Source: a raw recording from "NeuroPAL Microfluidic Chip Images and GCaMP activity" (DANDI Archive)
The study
Young adult C. elegans of a NeuroPAL strain, whose colour code lets neurons be identified in a separate still image, are held in a microfluidic chip. Their heads are imaged in 3D while two odours and a salt are presented in turn, to ask how activity across identified neurons represents chemical stimuli.

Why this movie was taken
It is one worm (20190929_03, strain OH16230, semi-immobilized) of a collection in which stimulus order varies. All neurons carry nuclear GCaMP6s (grey; nuclei brighten as calcium rises). Pulses: 2-butanone 19.8-29.8 s, 160 mM NaCl 79.8-89.8 s, 2,3-pentanedione 139.8-149.8 s. Spinning-disk confocal, 4 volumes a second, 3 averaged per frame (about 0.75 s a frame); excerpt of 0-179.2 s. One panel: maximum projection of 21 planes 1.5 µm apart, enlarged 2x, so nuclei at different depths can overlap. Pixels 0.267 µm. Fixed contrast, gamma 0.7, background at zero; motion and bleaching uncorrected. The view may be rotated or mirrored, no neurons are labelled, and fine specks behind the brain are probably autofluorescent gut granules.

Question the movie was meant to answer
Does the brightness of any head nuclei change around each chemical pulse, which ones, when, and does this differ between stimuli?

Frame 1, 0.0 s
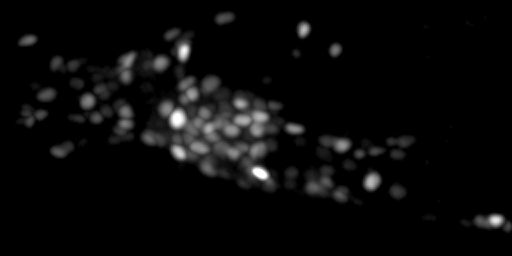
This is the head nervous system of a young adult *C. elegans*. Most of its neurons' cell bodies are packed into ganglia around the pharynx and the nerve ring, the neuropil where they synapse. Only nuclei are labelled, so dendrites, axons and the ring are invisible. The looser group at one end is probably the anterior ganglion near the nose. The dense mass behind it probably holds the lateral and ventral ganglia, and the trailing nuclei lead toward the body.

In other work, amphid neurons in the lateral ganglia send dendrites to the nose, where receptors detect chemicals: AWC and AWA are major odour sensors, and ASE senses salt. Receptor signalling opens or closes channels, changing calcium. Some cells respond to onset, whereas AWC is typically quieted by odour and activated by its removal. Interneurons then combine these signals with the animal's behavioural state.

The experiment asks which neurons carry butanone, salt and pentanedione signals. Now, almost 20 s before the first pulse, the brain is in its pre-stimulus state: most nuclei are dim to moderate, and a few in and beside the dense ganglia are very bright. These could be active cells or strong GCaMP expressers; one frame cannot separate the two, so this serves as the baseline.

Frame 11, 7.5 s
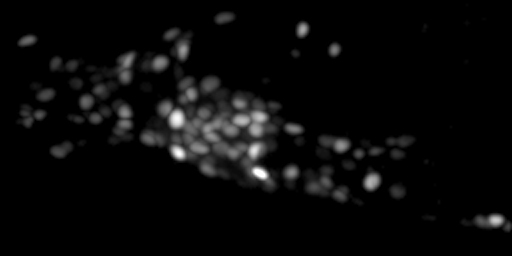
The brain is changing its internal activity before any odour or salt has arrived, and different neurons move in opposite directions. Calcium probably falls in the bright neuron just outside the dense ganglia, near the anterior group: its nucleus holds steady for about 2 s, then fades to a moderate level. Over the same few seconds, a neuron at the posterior edge of the dense mass brightens, as does one just behind it that was barely visible at first. Their neighbours stay nearly constant and hardly move, so tissue motion or bleaching is an unlikely cause.

In other whole-brain recordings, restrained worms switch spontaneously between opposing sets of neurons linked to forward and backward motor commands. A similar switch is plausible here, but these cells are unidentified. The fading cell's initial brightness was evidently at least partly activity, while the steady bright nuclei remain ambiguous. Such drifts mean a change near a pulse need not be a chemical response.

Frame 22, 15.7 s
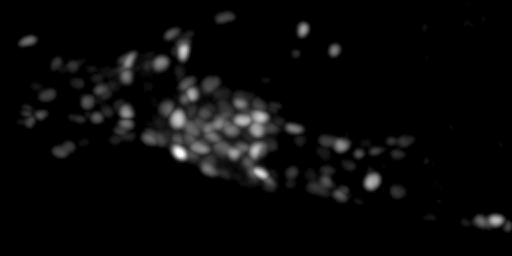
The brain reverses part of its earlier spontaneous shift, still about 4 s before butanone. The neuron just behind the dense ganglia stays raised until about 10.5 s, then loses its calcium signal and is dim again by 15.7 s. The very bright neuron at the posterior edge of the mass also declines. As they fall, the neuron just outside the mass near the anterior group, apparently the one that faded earlier, brightens from about 12.7 s.

These opposite changes, now seen in both directions, strengthen the case for competing network states, such as the forward and backward motor programs known from other worms, though the cells remain unidentified. The fall over several seconds probably combines declining activity with slow clearance of the nuclear calcium signal.

A large neuron at the anterior edge of the mass fades more gradually, so it may follow a different input. Most other neurons stay steady, which argues against bleaching or focus drift.

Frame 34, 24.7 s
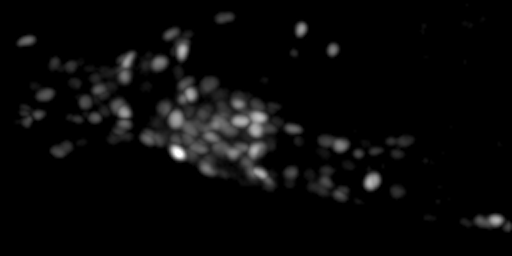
The brain answers butanone with small, local changes in opposite directions, not a widespread response. A neuron at the rear of the anterior group, faint beside a brighter neighbour before the pulse, begins to load with calcium at 21.7 s and is about three times brighter by 24 s. A lag of about 2 s could reflect odour arrival, circuit relay and calcium build-up. Its position does not suggest an amphid sensory neuron, so a downstream or motor neuron is my guess, and a spontaneous rise remains possible.

An elongated neuron inside the dense mass, beside the persistently brightest nucleus, does the reverse. It is steady until 20.2 s, then loses about a third of its signal by 24 s. In other work attractive odour lowers AWC calcium [PMC3426523], and the AWC-ON neuron detects butanone [PMC11775657], so this odour-locked fall makes AWC a candidate, though an unproven one.

The large neuron at the anterior edge of the mass was already fading before the odour, so its decline says little about it. The neuron just behind the mass begins to recover by 24.7 s; because it rose spontaneously earlier, this may be another shift in network state.

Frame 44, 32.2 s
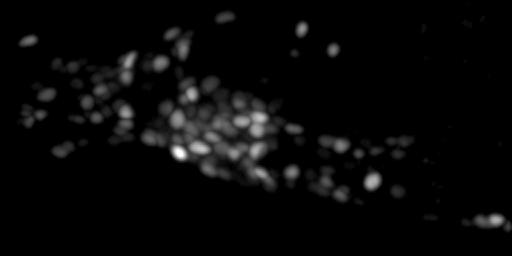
Butanone removal is followed at once by the clearest stimulus-locked event so far: the neuron inside the dense ganglia that odour had quieted, beside the persistently brightest nucleus, loads with calcium. Over the pulse it had lost nearly half its pre-odour signal. It is still dim at 30.0 s, rises by 30.7 s and is well above its pre-odour level by 32.2 s, while its neighbours barely change, so movement or focus does not explain it.

A fall during odour followed by rebound is the pattern expected of AWC, in which odour closes cGMP-gated channels and removal lets them reopen, depolarizing the cell. In other work AWC-ON detects butanone [PMC11775657], making it an attractive but unproven identity; a downstream interneuron remains possible after one pulse.

The neuron at the rear of the anterior group that rose with the odour sags during the pulse, then drops back to its pre-odour level within about 2 s of removal. Bracketed by both odour edges, its rise now looks stimulus-driven.

The neuron just behind the mass brightens further by about 27 s and stays raised, while the one outside it near the anterior group fades. Their opposition starts before odour removal, so it probably reflects the ongoing network switch.

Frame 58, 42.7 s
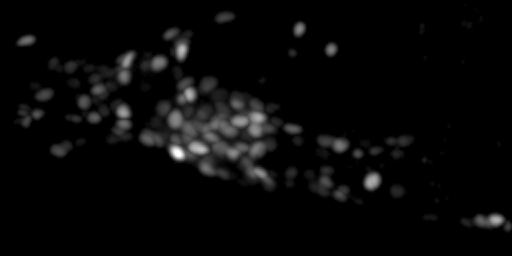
The neuron that loaded with calcium on butanone removal peaks early and then relaxes slowly. Beside the persistently brightest nucleus, it strengthens a little more by 33.7 s, then declines gradually and is still raised at 42.7 s, about 13 s after odour offset. A quick rise with a long tail fits an AWC-like OFF response, with slow decay probably reflecting adapting receptor signalling plus slow nuclear calcium and GCaMP6s kinetics. The time course does not identify the cell.

Meanwhile the network flips back. The neuron just behind the dense ganglia dims from about 33.7 s, steeply by 36.0 s, and is near its low level by 37.5 s, while the one outside the mass near the anterior group brightens from about 36.0 s and stays high. A neuron at the posterior edge of the mass fades more slowly. This repeats the pre-odour pattern, so it is probably a spontaneous motor-state switch, though odour removal could have influenced its timing.

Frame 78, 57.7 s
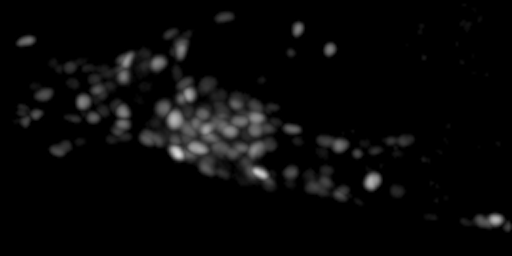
The brain goes through another spontaneous cycle and then recruits a wider set of neurons, with no chemical present and about 22 s before salt. The neuron just behind the dense ganglia gains calcium by 45.0 s, stays raised through about 50 s, and falls by 55.5 s. The one outside the mass near the anterior group fades during that rise and recovers only partly.

A different set then switches on almost together. The neuron at the posterior edge strengthens by 55.5 s and is very bright at 57.7 s, joined by the large neuron at the anterior edge, several cells within the mass and one in the anterior group, while an elongated neuron toward the rear of the mass dims. Such coordinated, opposing changes fit a shift in motor-command state, though no behaviour is visible here.

The posterior-edge neuron now rises as the cell behind it is low, so two opposing states are too simple. The large anterior neuron's recovery also shows that its earlier fade was reversible, not bleaching. The presumed OFF responder continues its slow decline.

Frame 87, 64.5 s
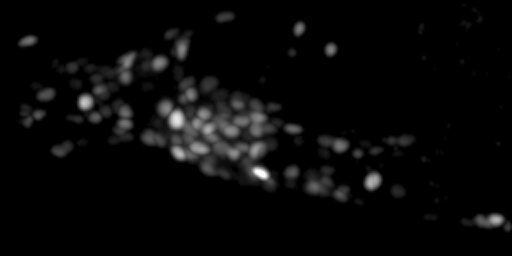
The network moves on within its spontaneous state, still about 15 s before salt, and the neurons that switched on near 57 s now separate into different time courses. One neuron well forward in the anterior group loads with calcium quickly, from moderate at 57.7 s to very bright by 61.5 s, holds through about 63 s and begins to fade by 64.5 s. The large neuron at the anterior edge of the dense mass climbs more slowly and stays high, while the posterior-edge neuron intensifies further.

Meanwhile, a smaller neuron near the front of the mass, a bright one at its anterior margin and one toward the rear of the anterior group all fade. With neighbours steady, focus drift is unlikely to explain these changes.

A brief burst beside sustained ramps suggests that the coordinated shift recruits cells in sequence. In other worms, command interneurons ramp while other cells fire at state transitions; that parallel is a guess here. These large chemical-free swings raise the bar for calling a salt response.

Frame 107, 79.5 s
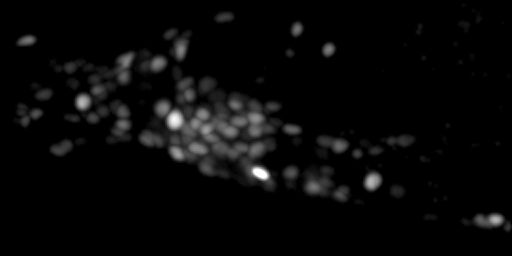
The brain settles into a sustained version of its spontaneous state, then begins another switch just before salt arrives. The neuron just behind the dense ganglia, which had risen modestly by 64.5 s, loses calcium by 66.7 s and stays low until about 77 s. The one outside the mass near the anterior group brightens over the same period and stays high through about 74 s. By 79.5 s this pair is reversing: the first is recovering and the second fading. Because this starts before the 79.8 s pulse, it cannot be a salt response.

The forward anterior-group neuron's burst decays to a moderate level, and one toward the rear of the mass falls by 69.7 s and stays lower. The posterior-edge neuron and the large anterior one instead remain very bright, although clipping in the former would hide further increases. Persistent recurrent drive could sustain them while the opposing pair cycles separately. Most other neurons are steady, giving a usable pre-salt baseline.

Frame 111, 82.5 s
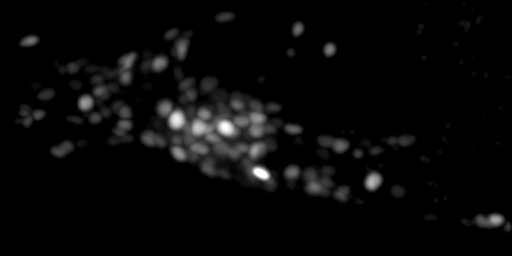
Salt brings the fastest and strongest stimulus-locked response so far: two neurons inside the dense ganglia load with calcium together. Neither stands out at 81.0 s; both rise by 81.7 s, about 2 s after nominal salt onset. By 82.5 s the central one is among the brightest cells in the head, while the more anterior one is clearly raised but weaker. Both emerge from dim nuclei overlapped by steady neighbours. The head shifts slightly backward by 82.5 s, but the rises began earlier and the neighbours stay constant, so movement is unlikely to explain them.

A third neuron, in the trailing group behind the mass, joins them at 81.7 s and has more than doubled by 82.5 s, so salt reaches beyond the dense ganglia. Its position suggests a relayed rather than a sensory response, which is a guess.

This ON response contrasts with the butanone OFF response. In other work ASEL responds quickly to a NaCl upstep, whereas ASER responds to a downstep [PMC6333676]. ASEL is therefore a candidate for one cell; the other could be another amphid neuron or a rapidly driven interneuron.

The neuron just behind the mass strengthens modestly, continuing its pre-salt recovery.

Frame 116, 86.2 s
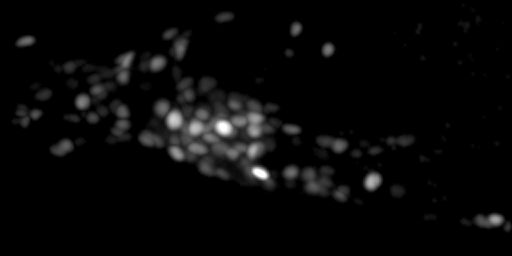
The salt-activated neurons part ways while salt is still present. The central one keeps loading with calcium until about 83.2 to 84.0 s, then stays at the display ceiling to 86.2 s, so a further rise or a modest early decline would be hidden. The more anterior one holds near its peak until about 84 s, then starts to fade, which suggests that its drive is adapting or being cut back. The one in the trailing group stays about three times its pre-salt level. In other work ASEL's response to a NaCl upstep decays at once toward steady state [PMC6333676]. The kinetics here do not settle which cell, if any, is ASEL; the others could be sensory neurons or downstream partners.

A small outlying neuron beside the anterior group now begins a slow ramp, up by about half since 82.5 s, perhaps integrating the salt signal.

The large neuron at the anterior edge of the dense mass, raised since about 57 s, loses calcium gradually, and several cells that had risen with it, inside the mass and in the trailing group, fade in step. The forward anterior-group neuron also dims. A shared decline fits one network state being pulled down, by salt or by another spontaneous change.

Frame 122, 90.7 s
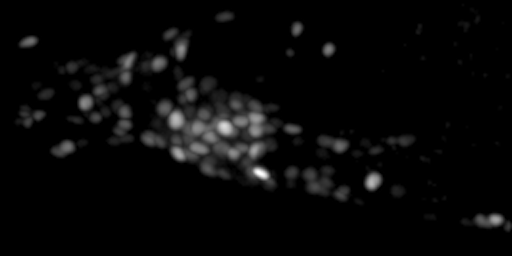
The salt response is now winding down, and salt removal starts a response of its own. The central salt-activated neuron comes off the display ceiling around 88.5-89.2 s and is clearly dimmer by 90.7 s. Because its decline becomes visible before nominal removal at 89.8 s, adaptation probably contributes, with loss of drive perhaps adding to the later fall. The more anterior salt neuron keeps fading into its neighbours. The outlying neuron beside the anterior group instead ramps to nearly three times its pre-salt level at 89.2 s and falls back as salt leaves.

At 90.7 s, two neurons brighten in the same frame: one lying between and slightly to one side of the two salt responders, and a small dim one wedged between the formerly brightest nucleus and the butanone OFF cell. The latter had dimmed as salt arrived and stayed flat throughout the pulse. The lag of about 1 s matches the butanone OFF event. In other work ASER gives a large, long-lasting response when NaCl falls [PMC6333676], so ASER is a candidate for one of them. This is only the first frame of the rise, but the head moves very little, so movement is an unlikely cause.

The neuron just behind the mass fades during late salt, probably continuing its spontaneous cycling.

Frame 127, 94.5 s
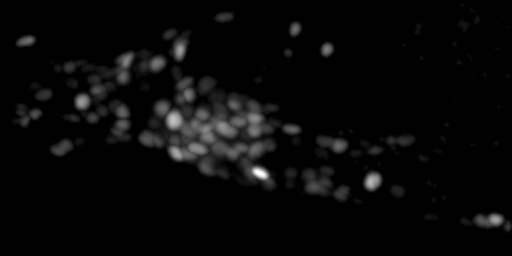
The salt response changes hands: the ON neurons lose their calcium while the OFF neurons gain it. The central salt-activated neuron falls fastest between 90.0 and 92.2 s, then more slowly, and by 94.5 s is little brighter than its neighbours. The more anterior one has nearly merged into its surroundings. Loss of receptor drive after salt removal, added to earlier adaptation, would explain this. The decline is much faster than the long tail after butanone removal, although nuclear GCaMP6s still slows the apparent shut-off.

Of the two OFF neurons, the one near the salt responders peaks at about 91.5 s and then begins to sag. The small one beside the butanone OFF cell climbs to more than twice its level during salt by 92 s and holds it to 94.5 s, outlasting the small head movements. Its fall while salt is present and sustained rebound on removal fit an ASER-like or AWC-like cell; the pixels cannot say which. The trailing-group salt neuron decays slowly and is still raised.

A neuron at the rear of the mass also dims, while the large anterior neuron starts to recover and the posterior-edge one stays high, so the sustained network state outlasts salt.

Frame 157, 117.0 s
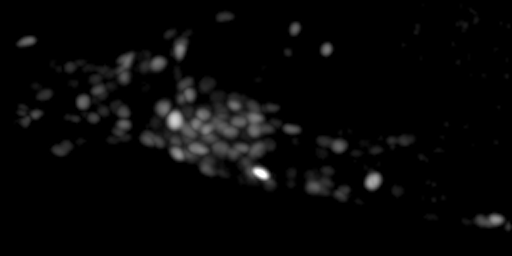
The brain returns from the salt response to its internal cycling. The central salt-activated neuron loses its last visible excess calcium by about 102 s, and the one in the trailing group by about 106 s. The small neuron that rose on salt removal relaxes slowly over some 20 s, a long tail like that of the butanone OFF cell.

The opposing pair then completes another cycle. The neuron just behind the dense ganglia rises by 102 s, stays raised through 109.5 s and is low by 113.2 s, while the one outside the mass near the anterior group fades and partly recovers by 117 s. A neuron at the rear of the mass rises and falls with the first, so it probably shares that network state. Another nearby peaks earlier, around 102 s, and fades as these cells rise, perhaps marking the transition.

The large anterior neuron rebrightens by 98.2 s and stays high, so its dip during salt was reversible; inhibition or spontaneous drift remains possible. The forward anterior-group neuron rises again to about 104 s and then fades, while the posterior-edge neuron remains clipped. These cells are therefore not controlled by the opposing cycle alone.

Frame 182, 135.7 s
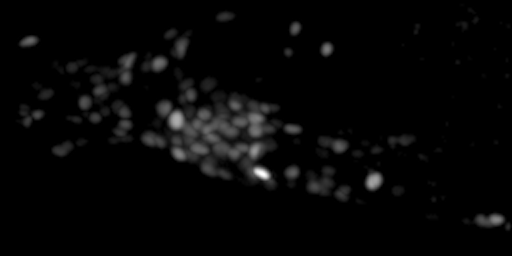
The brain holds one spontaneous state for about 10 s, then switches again well before pentanedione arrives. The neuron just behind the dense ganglia stays low through 126 s, gains calcium by 129.7 s and remains raised at 135.7 s. The neuron at the rear of the mass brightens with it, more clearly by 132.7 s, while the one outside the mass near the anterior group fades. This second joint rise strengthens the case that the first two share a network drive, opposed by activity in the third. Reciprocal inhibition between motor-command circuits is a plausible cause, but their identities remain unknown.

The large anterior neuron declines slowly across the interval, starting before the switch. It recovered from earlier fades, so activity probably contributes, although some bleaching is possible.

The former salt responders stay quiet. The network will probably meet the odour in this raised state, so a fall in these cells during the pulse could be ordinary cycling rather than odour inhibition.

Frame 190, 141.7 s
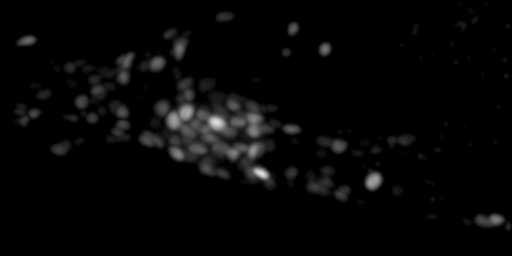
Pentanedione rapidly activates two neurons inside the dense ganglia, an ON response like that to salt but in different cells. Both stay quiet through 139.5 s, rise slightly at 141.0 s, then load strongly with calcium by 141.7 s, about 2 s after nominal onset. The central one becomes one of the brightest cells in the head; the weaker one lies beside the large anterior neuron. The head slides slightly forward, but neighbours keep their brightness, so movement is an unlikely cause.

The arrangement resembles the salt pair, yet the anterior cell lies about 5 µm from the anterior salt responder and the central one about 2 µm from the central salt responder, while both salt cells stay flat. The two chemicals therefore enter through neighbouring but separate neurons. Butanone evoked nothing at these sites, which argues against a generic reaction to flow switching. In other work AWA is the main sensor of the related diketone diacetyl [PMC9426779], making AWA a candidate; relayed input to interneurons is also possible.

The neuron just behind the mass dims between 139.5 and 141.7 s, but this may be another spontaneous switch.

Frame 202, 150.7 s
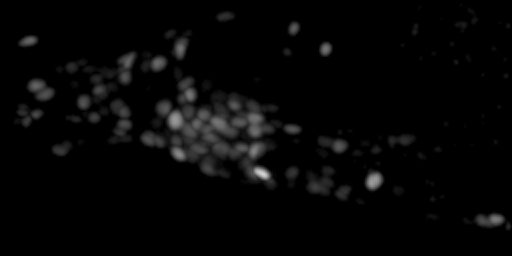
The pentanedione ON neurons peak for only a moment, then settle to a lower level while the odour lasts. The anterior one loses more than half its rise by 143.2 s; the central one loses more than half by about 144 s and then holds roughly a third of its peak excess until removal. Rapid receptor adaptation or inhibitory feedback could explain the sharp drop, since odour removal cannot. The central salt responder, by contrast, stayed saturated for several seconds.

Other neurons answer the odour more slowly. The rear anterior-group neuron that rose with butanone rises again, roughly doubling from about 143 to 147 s, so it may respond to both odours; it was silent to salt. The butanone OFF cell falls instead, losing about a third of its signal by 143.2 s and more later, again as an odour-inhibited AWC would. A large dim neuron at the edge of the mass fades almost to darkness.

A neuron near the front of the anterior group emerges from near darkness by 144.7 s and keeps brightening to 150.7 s, with its neighbour rising more modestly. It may be a delayed downstream response, though spontaneous recruitment is possible.

The neuron just behind the mass bottoms near 146.2 s, then recovers before removal; this may be a short spontaneous cycle.

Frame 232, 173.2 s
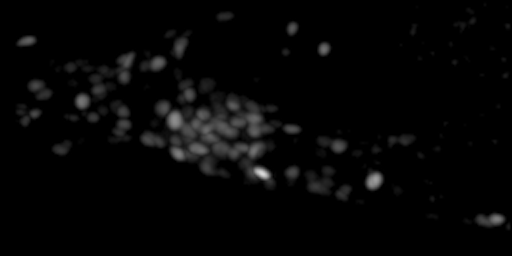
Pentanedione removal is followed by a modest OFF response, and then the brain goes through another internal cycle. The small neuron that had rebounded on salt removal, beside the butanone OFF cell, was flat during the odour, brightens by 151.5-153 s to about twice that level, and relaxes over the next 10-15 s. The pentanedione ON cells lose their remaining excess by about 154 s. In other work AWC-OFF detects 2,3-pentanedione [PMC11775657], so it is a candidate for the rebounding cell.

The butanone OFF cell does not rebound at once: it stays low until about 165 s, then slowly recovers, and by 173.2 s is near its pre-odour level. This may be late release from inhibition or spontaneous drift.

The neuron just behind the dense ganglia loses calcium by 154.5 s, is almost dark at 158-162 s, and recovers by 169.5-173.2 s. The one outside the mass near the anterior group does the reverse, while a neuron at the rear of the mass follows the first. This fits the recurring, probably motor-related competition, although odour removal may have influenced when it switched.

The neuron at the front of the anterior group peaks around 153 s and gradually fades, as does its neighbour. A different anterior-group neuron strengthens until nearly 170 s and stays raised.

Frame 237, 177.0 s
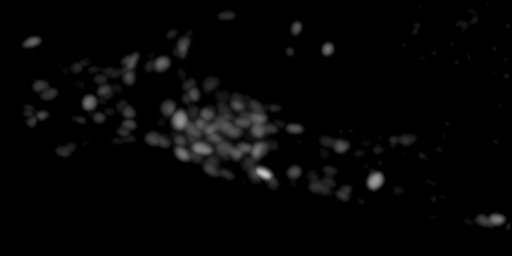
The brain largely holds the state it reached after its last cycle, about 24-27 s after pentanedione removal. The neuron just behind the dense ganglia stays moderately raised, and the cells that responded at salt and pentanedione onset remain quiet. The exception is the butanone OFF cell, low in the mass, whose recovery continues: it gains about another quarter since 173.2 s and now exceeds its level before pentanedione. A rise this late, with no stimulus near, suggests slow release from odour inhibition or spontaneous activity, not a direct reaction to removal.

The other change is mechanical: from about 175.5 s the head draws back slightly. The anterior group moves about a micron, while the trailing nuclei move less than half as far, so the tissue shortens rather than sliding as a block. Head muscle contraction or pharyngeal movement in the loosely held worm is a likely cause, though neither tissue is labelled. No switch in the opposing pair accompanies it, so this small movement cannot be tied to their cycling.

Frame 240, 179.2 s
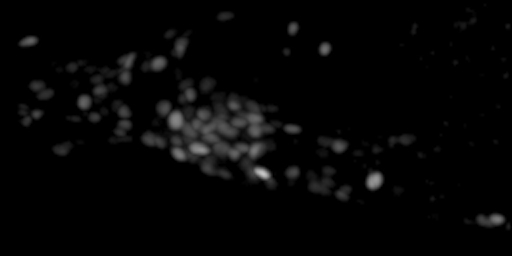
Most neurons hold their calcium state to the end of the recording, while the butanone OFF cell keeps brightening slowly. The neuron just behind the dense ganglia stays moderately raised, and the salt and pentanedione ON cells stay quiet almost 30 s after the last pulse.

The head relaxes forward after 177 s. The anterior group advances about a micron while the trailing nuclei move less than half as far, undoing the earlier shortening. Easing of a small head-muscle or pharyngeal contraction is likely. Nuclear brightness does not follow this movement, which supports treating the large changes seen earlier as calcium signals.

Across the movie, a sparse set of neurons followed the chemicals. Salt and pentanedione each switched on their own pair in the dense ganglia, and salt also raised a trailing-group neuron. One anterior-group neuron rose with both odours. One cell fell during both odours and rebounded at once after butanone only, while a small neighbour rebounded after salt and pentanedione. With one pulse each against strong spontaneous cycling, identities and reliability remain open.

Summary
The head ganglia link chemical sensing to ongoing network activity, and nuclear GCaMP6s reports each neuron's calcium with a lag. Before any pulse, unidentified neurons already rise and fall in opposition. The cell just behind the dense ganglia and the one outside them near the anterior group alternate throughout, with the first peaking near 9, 30, 49, 62, 85, 107 and 135 s. The posterior-edge and large anterior-edge neurons join a longer-lasting state from about 57 s, and the large anterior cell and several others dip together during salt. Similar dynamics in other worms reflect motor-command states, but behaviour is not visible here.

Chemical changes are sparser. Butanone lowers one neuron in the ganglia by nearly half; it rebounds at 30.7 s and decays slowly. Salt raises two neurons inside the ganglia and one in the trailing group at 81.7 s, and its removal raises two others at 90.7 s. Pentanedione raises a separate pair by 141.7 s, which peaks briefly and then holds a lower level until removal. Steady nuclei lose about a third of their brightness over the movie, probably by bleaching.

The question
Yes, and the pattern differs between stimuli, though each was given once. At onset, salt (81.7 s) and pentanedione (141.7 s) each activate two neurons in the dense ganglia, about 2 s after nominal arrival. These are different cells: the anterior ones lie about 5 µm apart and the central ones about 2 µm, and the salt pair is flat during pentanedione. Butanone activates neither pair. An anterior-group neuron rises with both odours (21.7-30 s and 143-151 s) but not salt. At removal, the butanone-inhibited cell rebounds (30.7 s), while a small cell beside it rebounds after salt (90.7 s) and modestly after pentanedione (151.5 s). The butanone OFF cell also falls during pentanedione and recovers only after about 165 s. In two other worms given the same sequence, a cell likewise falls during all three chemicals and rebounds promptly after salt and pentanedione but late after butanone, so this pattern is probably real. Single pulses, cycling, clipping and overlap limit reliability, and identities such as AWC, ASE or AWA are guesses.

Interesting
1. Two adjacent OFF cells divide the stimuli: one rebounds at once after butanone, the other after salt and pentanedione. In other work AWC-ON detects butanone and AWC-OFF detects pentanedione [PMC11775657], so they could be the left and right AWC overlapping in projection. I am confident of the timing and unsure of identity. Align nuclei in 3D to the NeuroPAL still, then repeat in *nsy-1* mutants, which have two AWC-ON cells and no AWC-OFF.

2. The opposing pair keeps cycling while the posterior-edge and large anterior neurons stay raised, so at least two internal processes seem to coexist. I am fairly confident of the dissociation, but its motor meaning is a guess. Test it with longer stimulus-free recordings, identified command neurons and simultaneous muscle calcium imaging.

3. A front anterior-group neuron emerges by 144.7 s as the pentanedione peak fades, then declines slowly. It could be a delayed downstream response or spontaneous recruitment; confidence is low. Randomly timed repeats with buffer controls, then the same pulses in *unc-13* mutants, which lack most synaptic transmission, would separate these.

